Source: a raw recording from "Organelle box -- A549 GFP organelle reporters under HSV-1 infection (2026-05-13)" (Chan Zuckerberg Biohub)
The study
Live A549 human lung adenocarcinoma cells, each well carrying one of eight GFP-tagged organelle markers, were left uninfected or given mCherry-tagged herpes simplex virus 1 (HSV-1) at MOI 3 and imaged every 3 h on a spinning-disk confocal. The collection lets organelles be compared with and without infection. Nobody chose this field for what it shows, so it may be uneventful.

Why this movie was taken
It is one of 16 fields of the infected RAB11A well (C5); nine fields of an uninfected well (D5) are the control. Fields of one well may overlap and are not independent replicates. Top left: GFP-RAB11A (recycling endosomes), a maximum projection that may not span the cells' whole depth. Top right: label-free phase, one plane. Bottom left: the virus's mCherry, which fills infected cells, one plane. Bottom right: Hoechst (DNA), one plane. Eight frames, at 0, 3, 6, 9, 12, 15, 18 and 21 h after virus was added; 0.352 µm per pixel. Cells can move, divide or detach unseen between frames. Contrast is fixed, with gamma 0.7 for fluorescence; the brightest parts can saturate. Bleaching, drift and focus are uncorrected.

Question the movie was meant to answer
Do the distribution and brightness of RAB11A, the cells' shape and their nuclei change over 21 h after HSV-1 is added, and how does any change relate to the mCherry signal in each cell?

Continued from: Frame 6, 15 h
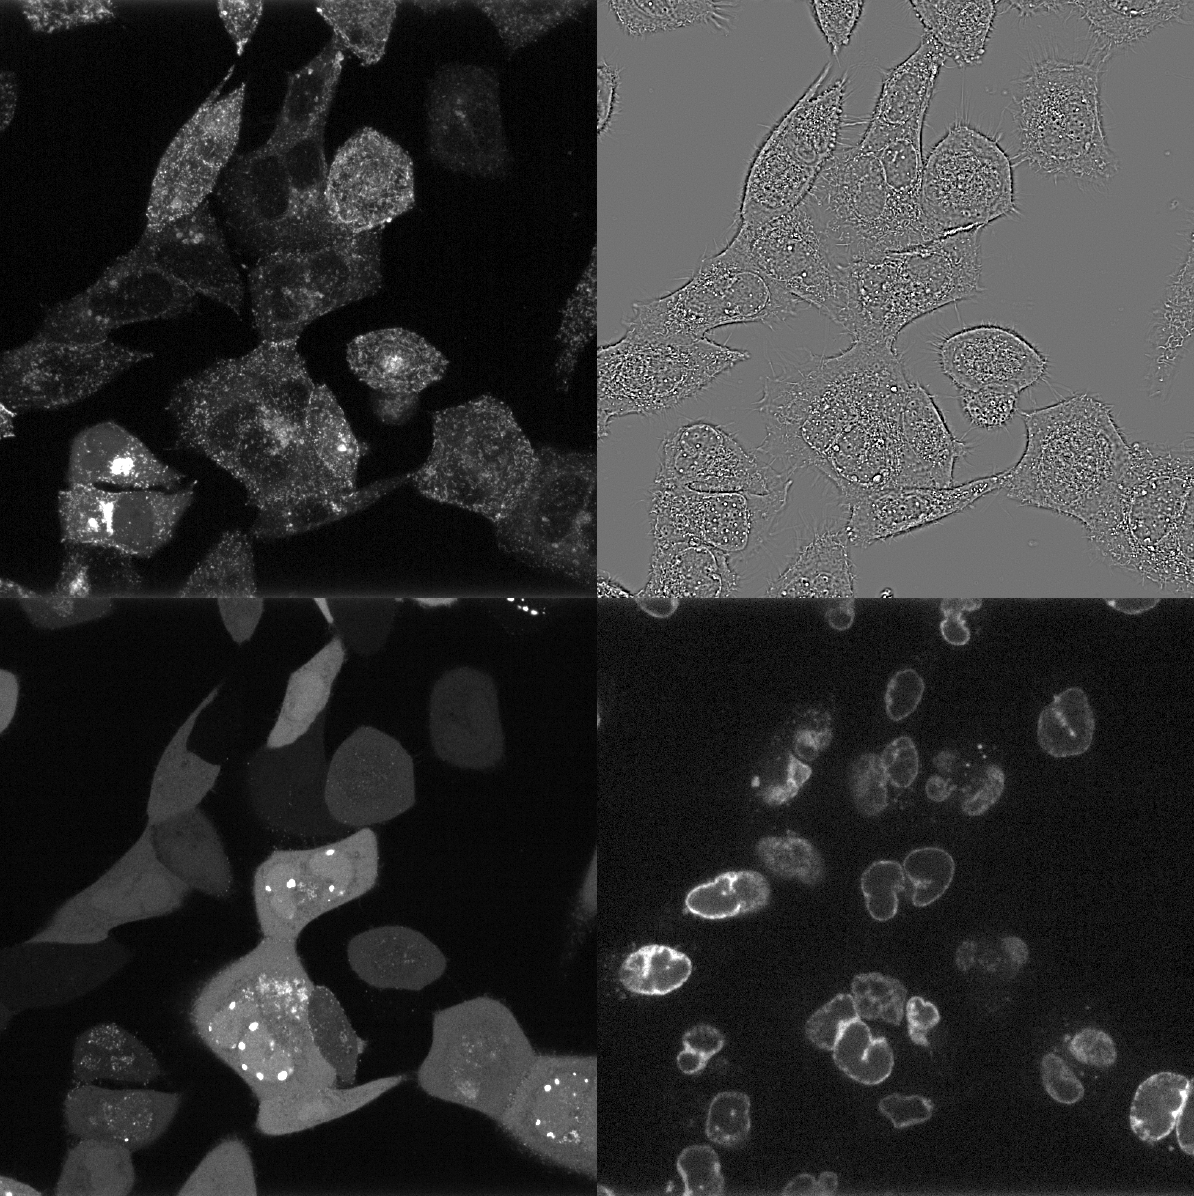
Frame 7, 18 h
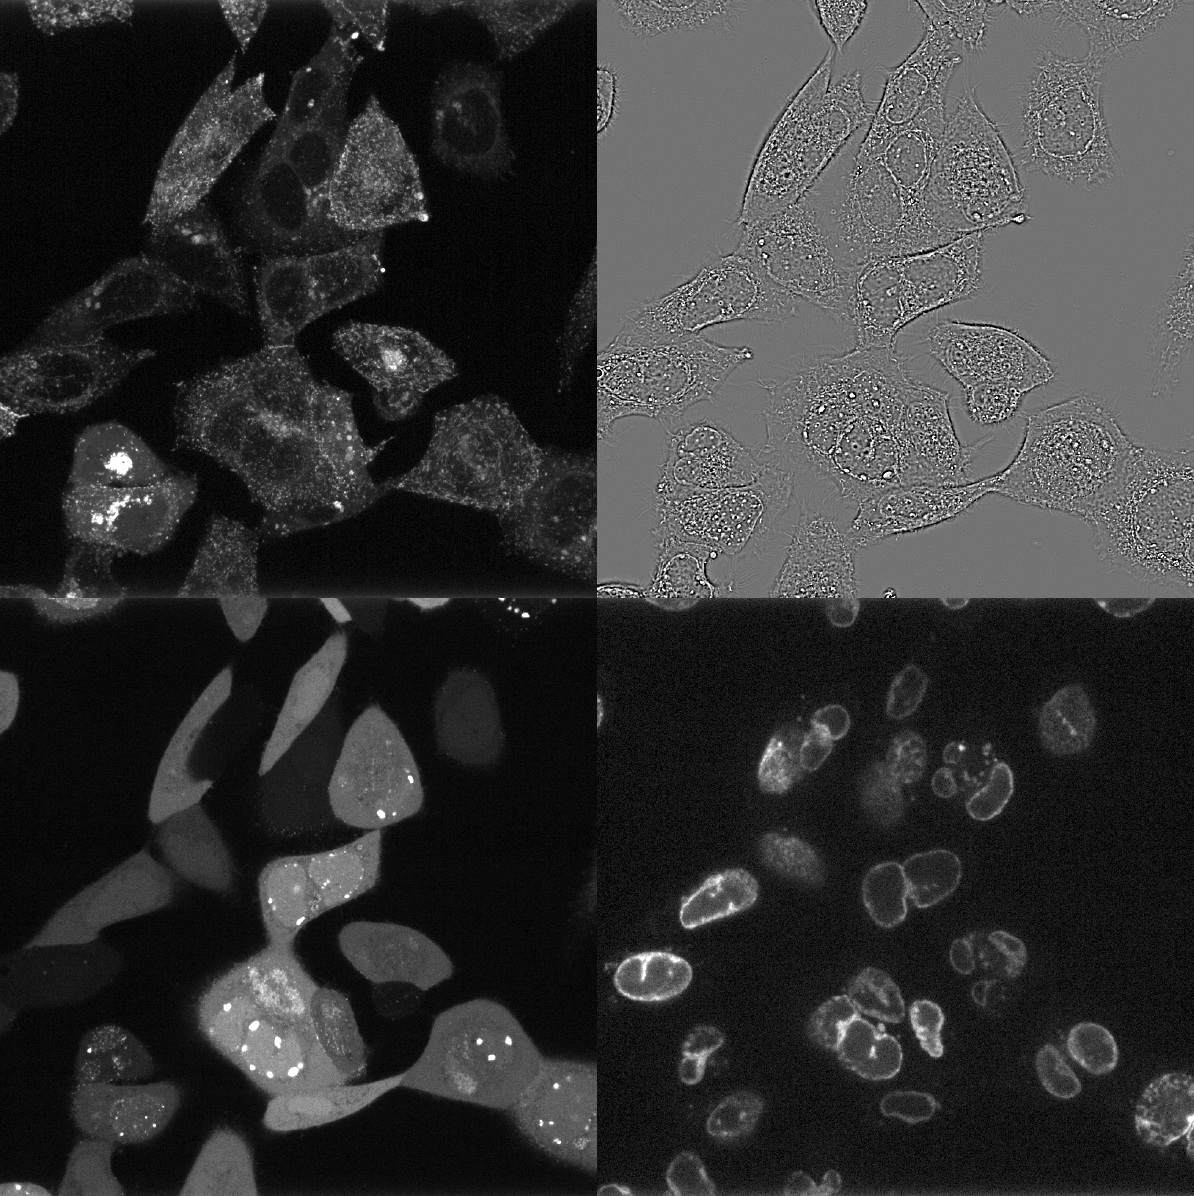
Infection has now become visible in every cell within the field's interior, without obvious collapse or lysis. The last dark cells, at the upper left and just below the oval cell, turn faintly mCherry-positive, while mCherry rises again in the upper-right and oval cells and the first gains compact foci. Both have regained points or corners, so their 15 h rounding was reversible rather than steady loss of adhesion.

In the large lower-centre cell, the bright mCherry foci around the lower nucleus, present since 9 h, persist, while a denser meshwork now covers its upper nucleus. The central binucleate cell's larger foci have partly given way to smaller ones near both nuclear rims, so foci redistribute and do not simply coalesce. They could be viral assemblies or reporter aggregates. Three foci now lie over a lower-right cell's nucleus, where two had disappeared at 15 h; its Hoechst rim is also sharper, so a plane change may explain part of this.

RAB11A stays massed in the upper lower-left cell but spreads into irregular clumps in its partner as their gap narrows. Both have modest mCherry, while stronger expressers remain mostly punctate, so recycling-membrane clustering is dynamic and still does not track reporter level.

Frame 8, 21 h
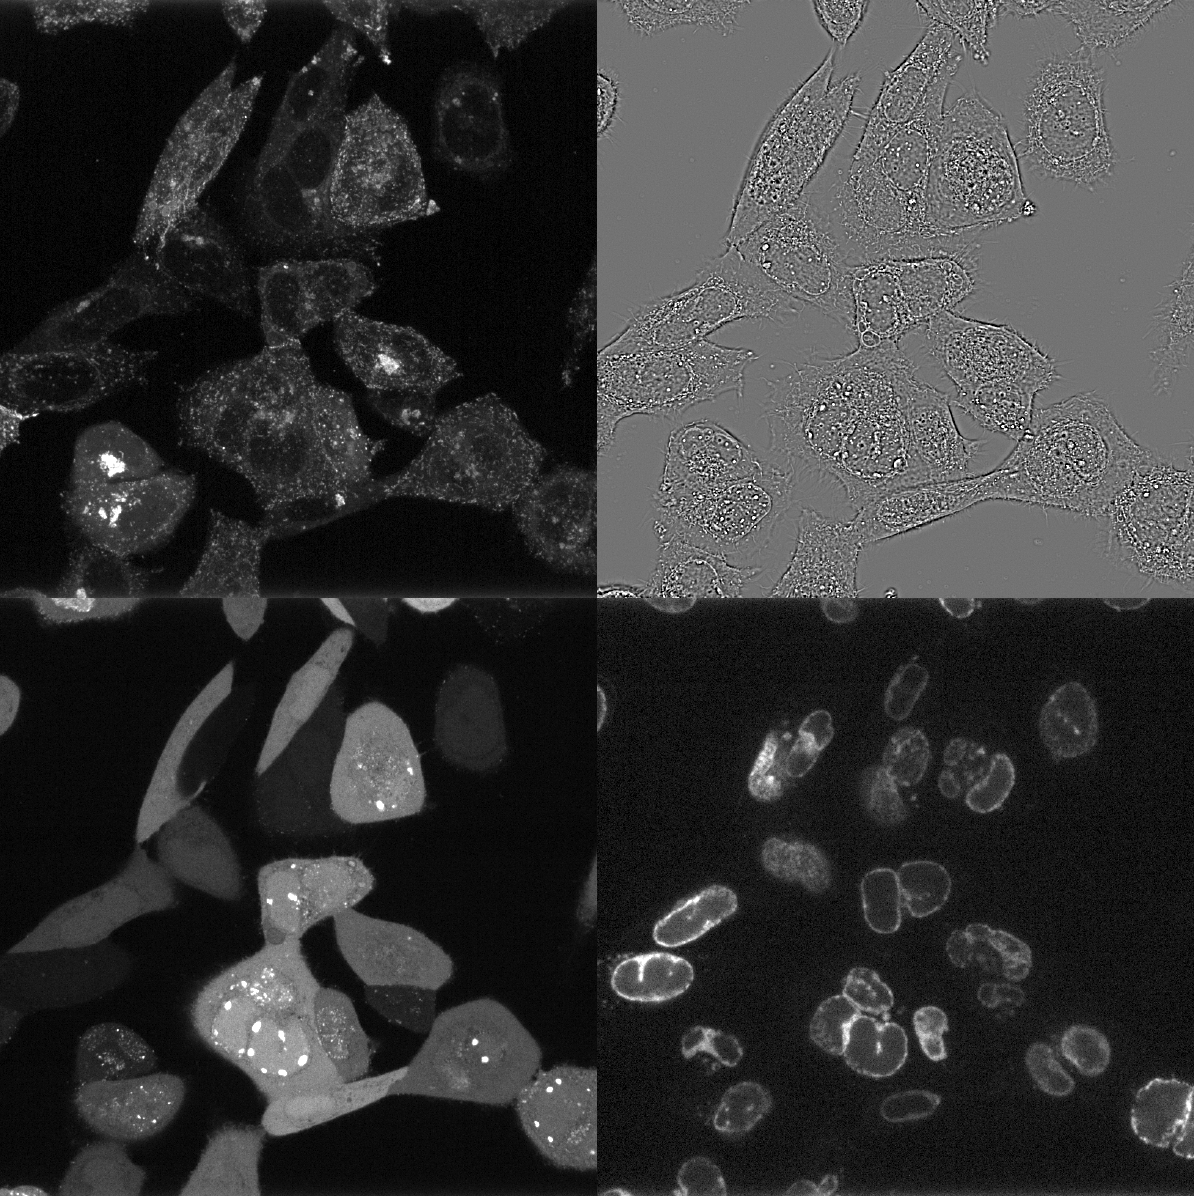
Infection is still advancing without visible lysis, and viral product keeps redistributing over nuclei. In the large lower-centre cell, the meshwork of mCherry over its upper nucleus has resolved into discrete foci, and the smaller cell beside it changes similarly. The upper-right cell gains fine puncta over its centre while keeping its large foci. Local assembly or aggregation could explain this, but one plane cannot exclude refocusing.

The upper lower-left cell keeps the Hoechst-rimmed dark lobes it has shown since 12 h, each filled with mCherry puncta, as expected if replication compartments occupy them. Its RAB11A mass lies between the lobes, still enriched in mCherry about 1.6-fold over the cytoplasm.

Adhesion remains dynamic: the small cell below the oval one spreads and the oval cell touches the central binucleate cell, while the lower-right corner cell retracts from its neighbour. A sharp mCherry step between the oval and small cells argues against their fusion.

RAB11A stays massed in the lower-left pair and oval cell, and juxtanuclear foci strengthen in the small cell and the one below the pair. Stronger expressers remain mostly punctate, so clustering is cell-specific. Uninfected cells also hold small juxtanuclear foci, so the foci alone do not mark infection; the large dense masses are what stand out.

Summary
HSV-1 uses the nucleus for genome replication and capsid assembly, then cytoplasmic membranes for final envelopment; other work implicates recycling endocytic membranes and Rab11 (PMC8262985), so RAB11A endosomes are a plausible resource. At 0–3 h these A549 cells formed a cohesive island with punctate RAB11A and no detectable mCherry. By 6 h the island was retracting into separate, spiky cells, mCherry was barely detectable in a few, chromatin had begun moving to some nuclear rims, probably displaced by replication compartments, and two lower-right cells had probably fused. By 9 h over a dozen cells expressed mCherry, and further probable fusions followed up to 15 h. Reporter rose in most positive cells and had reached every cell inside the field by 18 h. Chromatin clearing spread, and mCherry foci formed and rearranged over nuclei. RAB11A gathered into juxtanuclear masses in a minority of cells, including the lower-left pair from 12 h and the oval cell from 15 h. Shapes kept fluctuating after the early retraction, and no cell visibly lysed by 21 h.

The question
Yes for nuclei and shape, partly for RAB11A. Even chromatin becomes rims around dark interiors, first in a few cells at 6 h and in most in-focus nuclei by 12 h, including some with faint mCherry. A strict measure of hollow nuclei rises from under 10% to 30–40% here and in another infected field, but stays at 5% or less in three uninfected fields. Cells cover 70% of the field at 0–3 h and about 60% from 6 h on, mostly retracting before visible mCherry; in the uninfected fields coverage instead rises to nearly 100%. RAB11A redistributes in some cells (12–21 h) without scaling with mCherry: the modestly positive lower-left pair has the brightest masses, while several stronger expressers stay punctate. Uninfected cells keep small juxtanuclear foci but form no such dense masses. Total GFP falls by about 60% here and by about half in two other infected fields, against a change of −13% to +2% in uninfected ones. Per covered area the fall is 40–56% against 19–29%. Bleaching alone therefore does not explain the dimming if both wells had the same exposure. Viral host shutoff, known from other work (PMC7925104), is one possible cause, but the movie does not measure synthesis or endogenous RAB11A. One infected and one uninfected well were compared, so a well effect remains possible.

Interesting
1. In the upper lower-left cell, mCherry concentrates about threefold at the RAB11A mass at 12 h and stays enriched to 21 h, as diffuse GFP fades. Viral product may be collecting at recycling membrane, possibly for envelopment. High GFP-RAB11A could itself promote clustering, although a similarly bright uninfected group formed no masses. The enrichment is clear in one cell; its meaning is uncertain. Test with z-stacks of both channels, glycoprotein and capsid staining, endogenous RAB11A and electron microscopy.

2. Retraction, and in some cells chromatin clearing and fusion, preceded strong mCherry. Early viral proteins or host signalling could act before the reporter accumulates. I am fairly confident of the order and of the link to infection, less of the mechanism. Test with UV-inactivated virus, ICP4 and ICP8 staining, and a polymerase inhibitor.

3. Some mCherry foci over nuclei vanish and redistribute within 3 h, while the bright foci around one lower-centre nucleus persist from 9 to 21 h, rising from four to about eight. They could be viral assemblies or reporter aggregates; my confidence in either is low because one plane can lose them. Test with fast z-stacks, photobleaching recovery and capsid-protein staining.

